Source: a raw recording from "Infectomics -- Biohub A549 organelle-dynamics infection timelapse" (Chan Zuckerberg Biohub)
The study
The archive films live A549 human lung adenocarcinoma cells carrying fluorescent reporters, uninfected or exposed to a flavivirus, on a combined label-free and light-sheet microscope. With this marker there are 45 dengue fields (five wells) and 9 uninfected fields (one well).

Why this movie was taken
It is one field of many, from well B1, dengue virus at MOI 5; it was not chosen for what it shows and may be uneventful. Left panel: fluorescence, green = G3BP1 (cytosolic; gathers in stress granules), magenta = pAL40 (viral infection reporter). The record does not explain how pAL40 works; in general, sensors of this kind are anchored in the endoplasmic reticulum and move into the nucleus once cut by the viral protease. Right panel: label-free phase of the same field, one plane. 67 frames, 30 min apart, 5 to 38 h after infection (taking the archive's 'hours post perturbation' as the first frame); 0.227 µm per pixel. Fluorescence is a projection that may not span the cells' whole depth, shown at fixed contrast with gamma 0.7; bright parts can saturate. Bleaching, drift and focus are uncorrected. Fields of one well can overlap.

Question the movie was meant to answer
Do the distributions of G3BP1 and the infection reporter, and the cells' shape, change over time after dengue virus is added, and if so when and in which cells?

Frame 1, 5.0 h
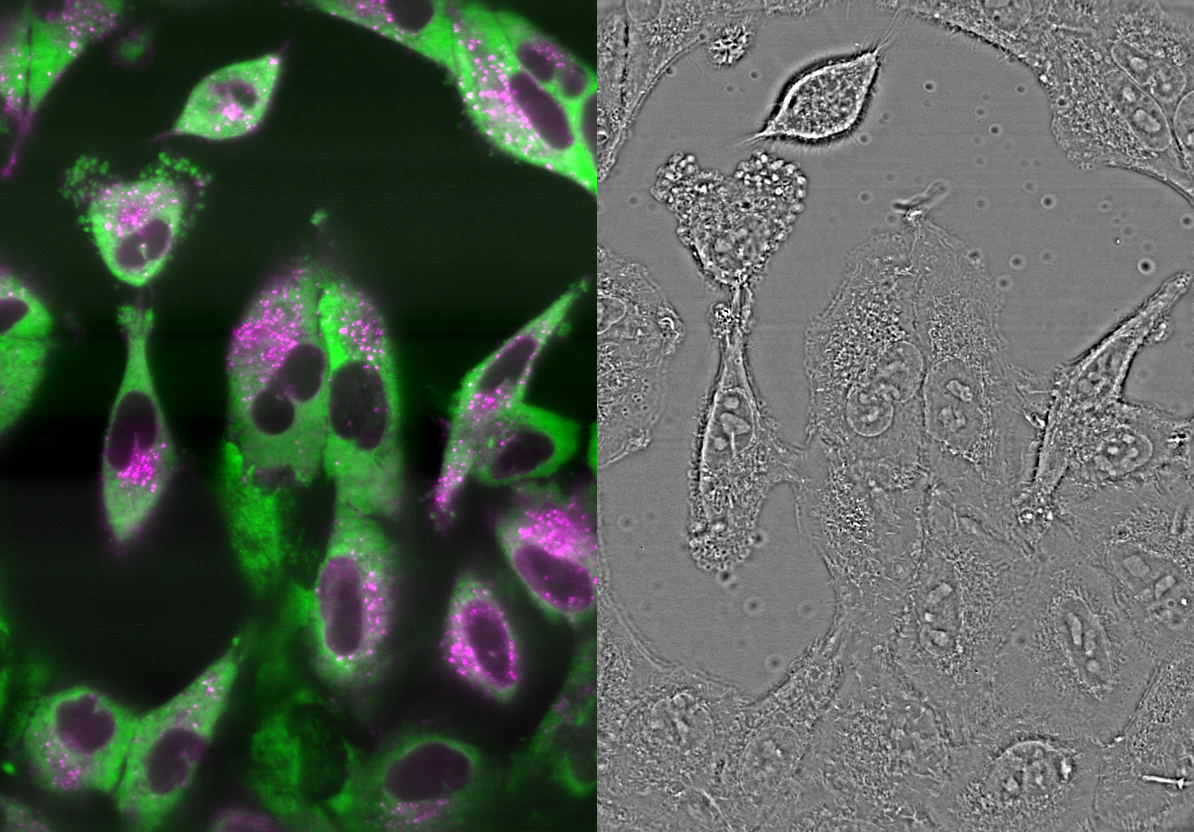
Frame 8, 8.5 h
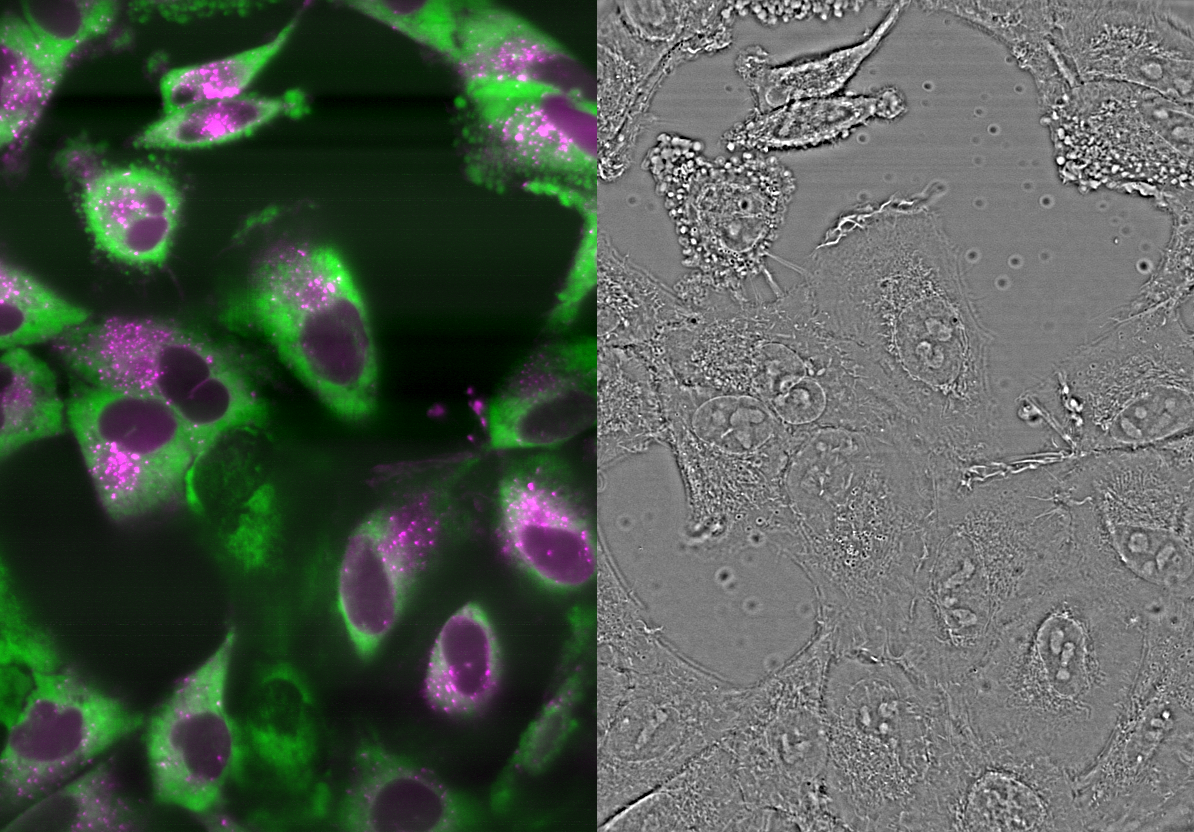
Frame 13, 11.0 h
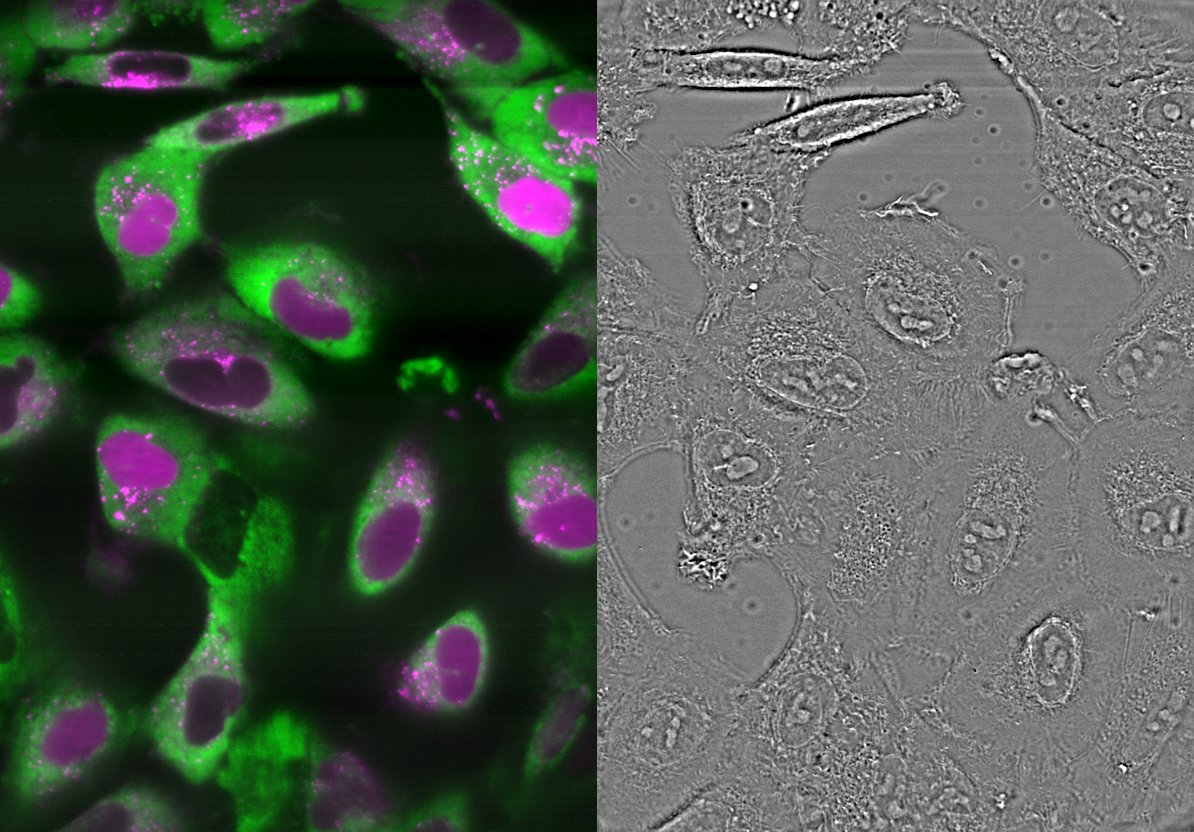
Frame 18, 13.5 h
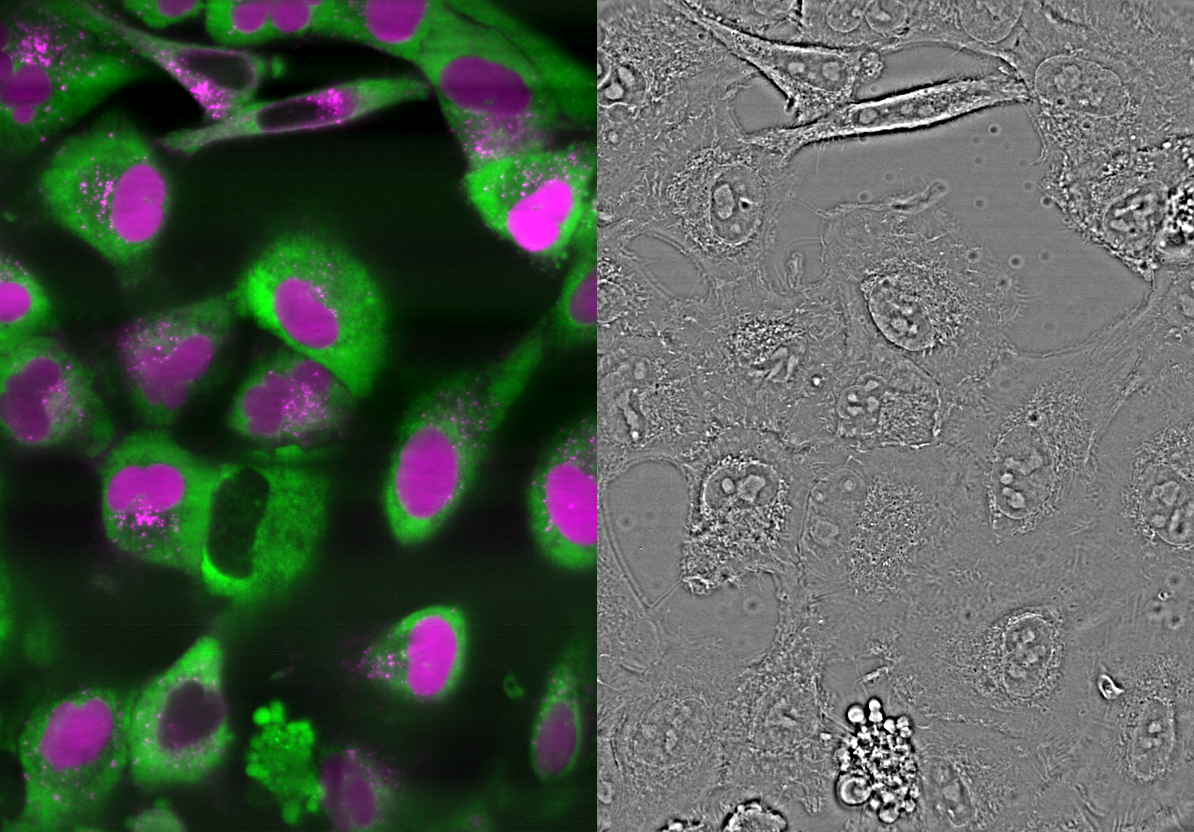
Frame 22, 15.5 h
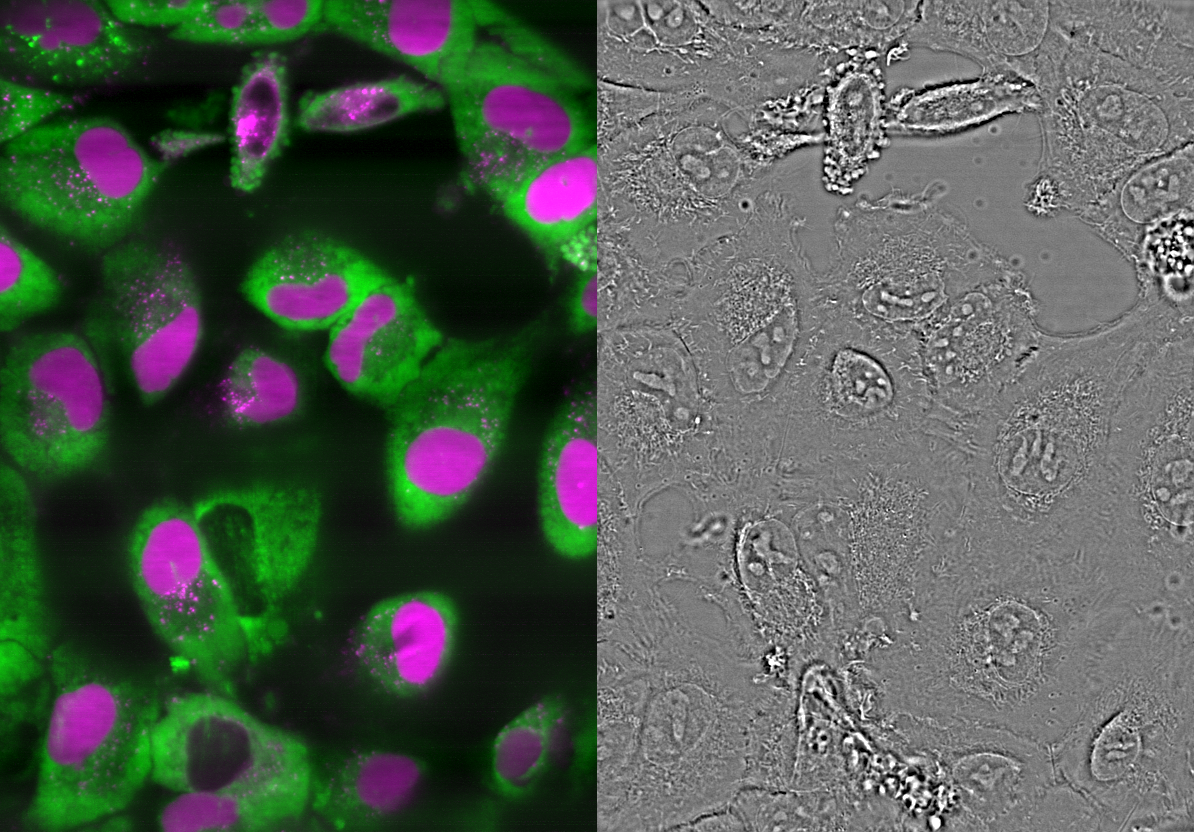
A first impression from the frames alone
Two sisters stay reporter-positive but nucleus-negative among activated cells. Seen: both sisters keep dark nuclei beside abundant pAL40 puncta, one until it leaves near 28 h and the other to 38 h, although most neighbours activate by 17.5 h. They also share a small, spindle, motile and blebbing form. The persistence of puncta here, while they thin in many activated cells, fits uncleaved reporter. Inference: a heritable resistant state, chance escape or a defective reporter copy.

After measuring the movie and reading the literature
Two sister cells stay unlit in dengue culture
In one dengue-treated field, 16-17 of 18 sampled neighbouring nuclei had switched on an infection reporter by 17.5 hours while both daughters of one early division had not; that is a single family, so it does not show an inherited resistance.

First, what could not be tested: no viral protein or RNA, no interferon readout and no test of the reporter exist in these movies, and one clear family cannot show inheritance. The cause is therefore open.

What is seen: a spindle cell divides at 5.5-6.0 h and 2 of 2 daughters keep dark nuclei, one to 38 h and one to 26.5 h when last measured. At 17.5 h, 16 or 17 of 18 hand-chosen neighbours are lit, depending on the measure; at 38 h, 14 or 15 of 15. Nine of nine uninfected nuclei are dark at 38 h. By the second measure the upper sister is at or below 17.1 in 22 of 24 samples and the lower at or below 14.2 in 14 of 16, while the 16 lit neighbours at 17.5 h read at least 31.7. High samples mostly reflect puncta over the small nucleus, which the projection cannot separate. At 8.0 and 9.5 h the upper nucleus is too masked to call.

Three measurements went against the first account. Puncta thin in the uninfected field as well, so their persistence does not prove uncleaved reporter, and the upper sister's own puncta dim. A third spindle cell touches the upper sister between frames 12 and 13; nuclear signal and punctum pattern favour the stated track at about 85-90%. G3BP1 foci do not separate this cell from infected or uninfected cells.

Escape is not unique: in 1 of 4 other dengue fields a dark cell divides at 31.5 h, and the one daughter followed is dark at 38 h. It is not a small spindle, so shape is not a shared marker.

The mother divided when all 12 sampled neighbours at the first frame were still dark. If it was not productively infected, both daughters begin uninfected with no heritable trait, so they count as one event. A late second family activated in both daughters but unequally, 71 against 42 at 30 h; shared timing or shared susceptibility could explain this.

The most likely cause, about 55%, is initial escape with later chance or interferon protection. Interferon-responding A549 cells stay dengue-negative with rare exceptions (PMC4697809), though interferon does not protect every cell. A defective reporter copy (about 20%) and heritable low susceptibility (about 10%) remain. The nearest paper opened, PMC5850402, already shows reporter-negative A549 cells persisting and surviving in Zika-infected cultures. What is left as new is a single concordant sister pair.

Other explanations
1. Defective or poorly cleaved reporter shared by both sisters, about 20%. For: some cells in A2 and A3 lack visible pAL40, so the line is mixed, and some in A2 look granular late, so a dark reporter does not prove absence of infection. Against: reporter abundance and location look normal; competence untested.
2. Pre-existing heritable low susceptibility, about 10%. For: 2 of 2 sisters agree; a second family was late (mother 8-13 at 16.5-19.5 h; daughters 14.5 and 14.2 at 22 h). Against: those daughters diverge to 70.7 and 42.0 by 30 h; shared infection timing predicts agreement as well; no older kin traced; no chance comparison possible with one to three families.
3. Slow or abortive infection below threshold, about 7%. For: the late family shows slow rises exist. Against: A shows no upward trend to 38 h.
4. Track swap at frames 12-13, about 10-15% for the sister relationship only, and overlapping the explanations above.
5. Imaging artefact for the darkness, about 3%. The projection could add puncta over a nucleus, making it look brighter, and may omit depth; a partial-depth projection could in principle miss nuclear signal, but not plausibly in most of 24 frames while lit nuclei show beside it and the nuclear outline is resolved. Saturation, bleaching and the frame-41 stage jump cannot explain it.

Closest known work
Nearest opened: PMC5850402 (passages opened), A549 with an NLS-GFP protease reporter for Zika. Same: nuclear entry from 8-10 h, reporter-negative cells persisting in infected cultures and mostly surviving (fewer than 10% dead by 40 h). Differs: Zika, no sister cells in the passages read.
PMC4697809 (passages opened): A549, live dengue with interferon-response reporters. Same: uninfected cells persist, and interferon-responding cells stay virus-negative with rare exceptions. Differs: lower MOI in live imaging, replication-reporter virus, no sister analysis in the passages read.
PMC9640912 (passages opened): ER-anchored reporter, U2OS, dengue at MOI 10, nuclear signal from about 8 h, half-maximum about 14 h. Differs: 20 h imaging; no escapees or sisters in the passages read.
Openings only, not opened: PMC9682998 (RSV-induced interferon protecting A549 cells); PMC13307960 (heritable innate expression states in macrophages).
Left as new: only that two daughters of one early division both stay dark (n = 1 family). Searches for sister correlation in infection showed no direct animal-cell match.

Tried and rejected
Lowest-G3BP1 disc: sometimes falls on puncta or outside the cell, so a second measure and crops were added. Two measures disagree on one edge neighbour at 17.5 h and one rounded cell at 38 h; both counts are given.
Watershed to settle the frame 12-13 identity leaked between cells and was dropped.
Puncta loss as a sign of cleavage: rejected, the uninfected field loses puncta too.
Absence of G3BP1 foci as support for non-infection: rejected, the counter gives 1-8 in uninfected cells and so does not discriminate. My first version used it by eye; withdrawn.
My first version also said the nucleus was visibly dark at all outlier frames; that is not so for A at 8.0 and 9.5 h.
Reporter-null cells in A2 and A3 were not counted as escapees. Sister concordance against chance was not tested: too few families.
Escape fraction was not computed: neighbour nuclei were hand-chosen and incomplete.

